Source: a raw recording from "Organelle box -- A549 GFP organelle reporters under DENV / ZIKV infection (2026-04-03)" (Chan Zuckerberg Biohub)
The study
Live human A549 lung adenocarcinoma cells, each well carrying one GFP-tagged organelle marker, were imaged every 6 hours under four conditions: two uninfected replicate wells, dengue virus infection and Zika virus infection.

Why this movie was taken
It is one of 8 fields filmed with this marker in the dengue well (C4), part of a systematic collection in which uninfected and Zika wells can be compared; it was not chosen for what it shows. Left panel: GFP-tagged RPL36, a marker for ribosomes, as a spinning-disk maximum projection that may not span the cells' whole depth, with gamma 0.7 and fixed contrast; the brightest parts can saturate. Right panel: label-free phase of the same field, one plane, reconstructed from brightfield. 0.352 µm per pixel. Only 4 frames, at 0, 6, 12 and 18 h after the first; filming began a few hours after virus was added, dose not given. No channel reports which cells are infected. Cells can move, divide or detach unseen between frames. Bleaching, drift and focus are not corrected. Fields of one well may overlap and are not independent replicates.

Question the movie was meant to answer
Do the distribution or brightness of the RPL36 reporter, or the shape and number of the cells, change over 18 h in a dengue-exposed well, and if so how?

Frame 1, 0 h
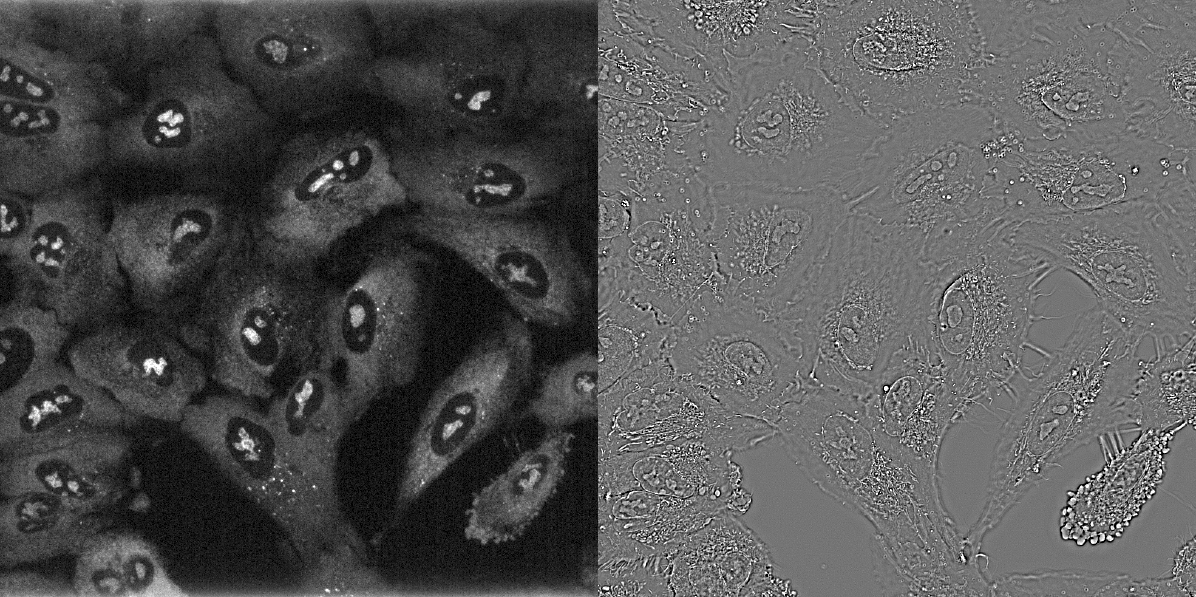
These A549 lung carcinoma cells report where they build and use ribosomes. RPL36 belongs to the large (60S) subunit: known biology has it made in the cytoplasm, imported into the nucleus, assembled with rRNA in nucleoli, then exported in pre-60S particles that mature for translation. Dengue virus, a positive-strand RNA virus, has its genome translated by these ribosomes at the ER, so infection could alter ribosome production, their distribution or cell survival.

At this first time point the pathway looks intact in most cells. RPL36 is concentrated in one to several lobed nucleoli, scarce in the surrounding nucleoplasm, and spread through the cytoplasm, as expected if subunits are assembled and exported; a tagged protein not incorporated into ribosomes could contribute. Several cells carry bright cytoplasmic puncta, possibly lysosomes or reporter aggregates, which this marker cannot identify.

Most cells are flat and spread in a partly open monolayer, with thin fibres reaching into the gaps. One cell beside the gap is contracted and covered in blebs, with retraction fibres still anchoring it. Its persisting nucleus and nucleolus argue against metaphase; it may be stressed, dying or respreading after division. Nothing here shows whether it, or any neighbour, is infected.

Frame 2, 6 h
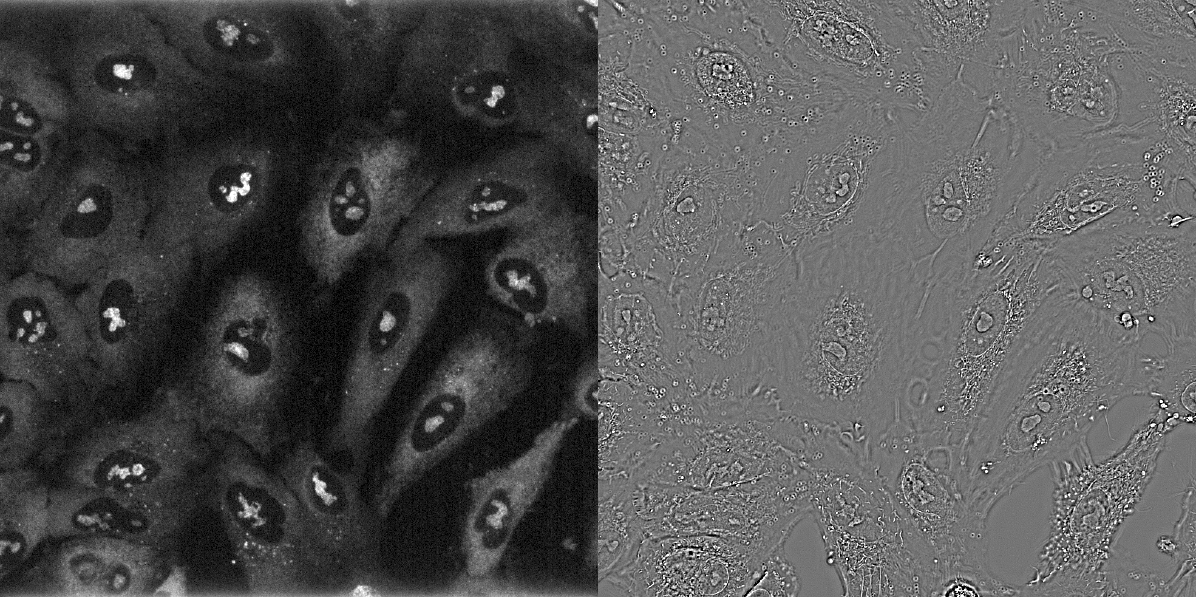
The blebbed cell beside the gap has most likely recovered. A cell in that position is now elongated and spread, free of most blebs, with a dark nucleoplasm and bright nucleolus. This weakens the dying reading and favours transient contraction or respreading, although identity across six unseen hours is not certain.

The other cells have migrated and reshaped, and spreading cells have largely covered the lower-left gap. The number of nuclei in view is similar, so there is no sign of widespread death. A round, bright cell at the lower edge could be dividing or detaching, but it is cut off.

RPL36 remains concentrated in lobed nucleoli and present throughout the cytoplasm, so its localisation gives no sign of a general nucleolar block. One central cell has a deeply indented nucleus with its nucleolus beside the cleft, and brighter cytoplasm around it. Mechanical reshaping is plausible, as is stress, and nothing here ties it to dengue. Stronger cytoplasmic signal in such cells may reflect thickness rather than more ribosomes.

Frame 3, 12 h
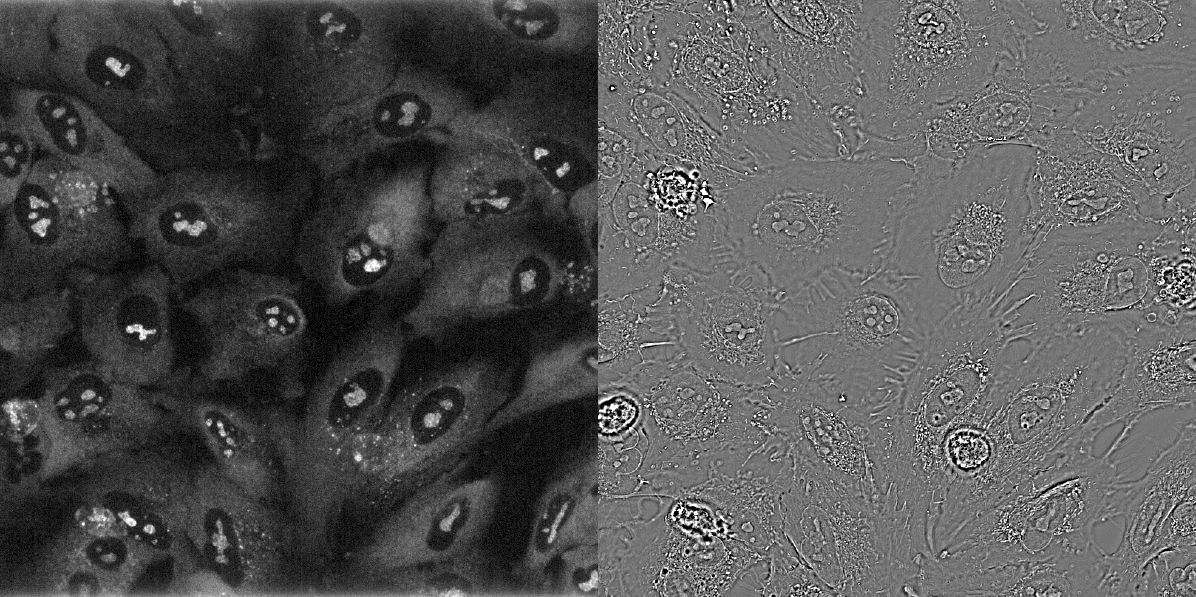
Some cells have probably died in this interval. About five compact, granular, strongly refractile bodies now lie on or beside the flat cells, where 6 h showed only the cut-off round cell at the lower edge. Most contain clustered RPL36 puncta without a clear nucleus or nucleolus, which fits condensed or fragmented cells better than mitosis. They could also have drifted in, and their puncta should not be read as a ribosome response in the cells beneath them.

The attached cells keep migrating and spreading, with nuclei about as numerous as before. Their RPL36 still fills lobed nucleoli and cytoplasm, so a general nucleolar collapse remains unsupported.

Two cells have a rounded patch of diffuse RPL36 against the nucleus, beside granular cytoplasm. Ribosome-rich ER or locally thicker cytoplasm could produce this. Dengue is known to remodel perinuclear ER, but the patches do not identify infection, and the deaths need comparison with uninfected wells.

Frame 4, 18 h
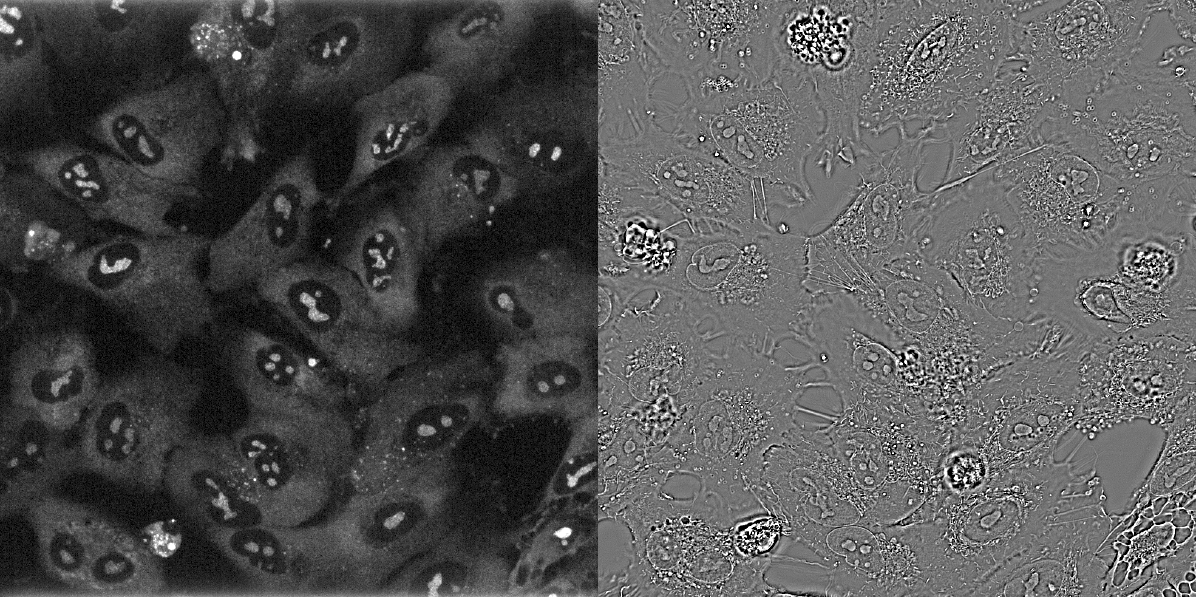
One cell at the lower-right edge has filled with large vacuoles, the clearest new change of the interval. Phase shows a honeycomb of rounded compartments, the largest about 5-7 µm across, and RPL36 is squeezed into thin strands of cytoplasm between them. A single compact, very bright RPL36 focus, probably its nucleolus, sits in diffuse signal without the sharply dark nucleoplasm of its neighbour, so this nucleus may be failing, although overlying cytoplasm could fill it in. Swollen ER, endosomes or macropinosomes could produce the vacuoles. Zika can cause extensive ER-derived vacuolation before a paraptosis-like death (PMC6971992), but so can unrelated stress, and a single cell cannot separate these.

Another cell, beside a refractile body, has a nucleus pinched into two unequal lobes, with its nucleolus in the larger, probably from mechanical deformation or stress.

Five compact refractile bodies and two looser granular masses are present. Four of the five lie within about 10-22 µm of bodies seen at 12 h, so dead cells probably persist on the layer; only one compact body is clearly new, and death does not clearly accelerate. Three still hold bright RPL36 clusters, while one holds few puncta and another almost none, as expected if remains lose or degrade their contents, or lie outside the imaged depth.

A diffuse RPL36 patch again lies in the hollow of one curved nucleus, under a granular mass. Uninfected cells can show a similar patch in a nuclear hollow, which favours locally crowded or thick cytoplasm over a virus-specific compartment.

Most cells continue to migrate and reshape, with nuclei as numerous or slightly more so and RPL36 still in nucleoli and cytoplasm.

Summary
A549 cells import RPL36 into nucleoli, assemble it into large ribosomal subunits and export these for translation; dengue virus relies on the same ribosomes. Throughout the movie, RPL36 stays concentrated in lobed nucleoli, scarce in nucleoplasm and spread through cytoplasm, so its steady-state localisation persists, although this does not measure ribosome production or translation.

At 0 h most cells are flat, and one beside the gap is contracted and blebbed. By 6 h a spread cell occupies that position, probably the same cell recovered, and neighbours have partly covered the gap. At 12 h five refractile, mostly punctate bodies, probably dying cells or their remains, lie among attached cells, and two cells carry diffuse perinuclear RPL36 patches. At 18 h four of these bodies probably persist, some with little RPL36 left, one compact body is new, two looser granular masses are present, and one edge cell is heavily vacuolated. Attached cells keep migrating. Infection status remains unknown.

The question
Largely answered for this field, but not for its cause. RPL36 shows no general redistribution: nucleoplasm stays at about 0.4 of cytoplasmic brightness, and nucleoli at about 2-3 times cytoplasm, in all four frames, overlapping three uninfected fields. Median cytoplasmic signal falls by about 15%, which bleaching, focus or cell spreading could explain. Nuclei in view, counted by eye and including cut-off ones, go from about 26 to about 32, so there is no net loss of attached cells; entry, exit and division are unseen.

The clearest change is in shape and survival: compact refractile bodies rise from none fully in view at 6 h to five at 12 h and five, plus two looser masses, at 18 h. Three uninfected fields from two wells show no such bodies at any time. A second field of the dengue well has them throughout, with one already at 0 h, while one Zika field has none. Extra death in the dengue well is therefore a real contrast in these fields, but one dengue well, with no infection label, cannot separate virus from a well difference.

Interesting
1. The edge cell at 18 h confines RPL36-bearing cytoplasm between large vacuoles and has lost the sharply dark nucleoplasm of its neighbours. The vacuolation is clear; its cause is not. Swollen ER, endosomes or macropinosomes are candidates. ER and endosomal markers, dextran uptake and viral-antigen staining could separate them, with frequencies compared across wells.

2. Refractile bodies lie on or against living cells at 12 and 18 h, most with RPL36 puncta at 12 h but fewer at 18 h. Neighbours might be engulfing dying cells, as airway epithelial cells can (PMC7448217), which would put foreign RPL36 inside them; simple adhesion is equally possible. Confidence in uptake is low. Z-stacks with membrane, death and acidic-compartment dyes, imaged every few minutes, would test it.

3. Two cells at 12 h, and another at 18 h, have a diffuse RPL36 patch beside the nucleus, about 1.1 to 1.7 times the nearby cytoplasm. A similar patch fills a nuclear hollow in an uninfected cell, so it is not specific to virus exposure. Dengue does enlarge and rearrange ER by 12 h in other cells (PMC3366941), but locally thick cytoplasm or overlap is at least as likely here. Z-stacks with ER, rRNA and dengue dsRNA or NS3 labelling would test this and any link to infection.

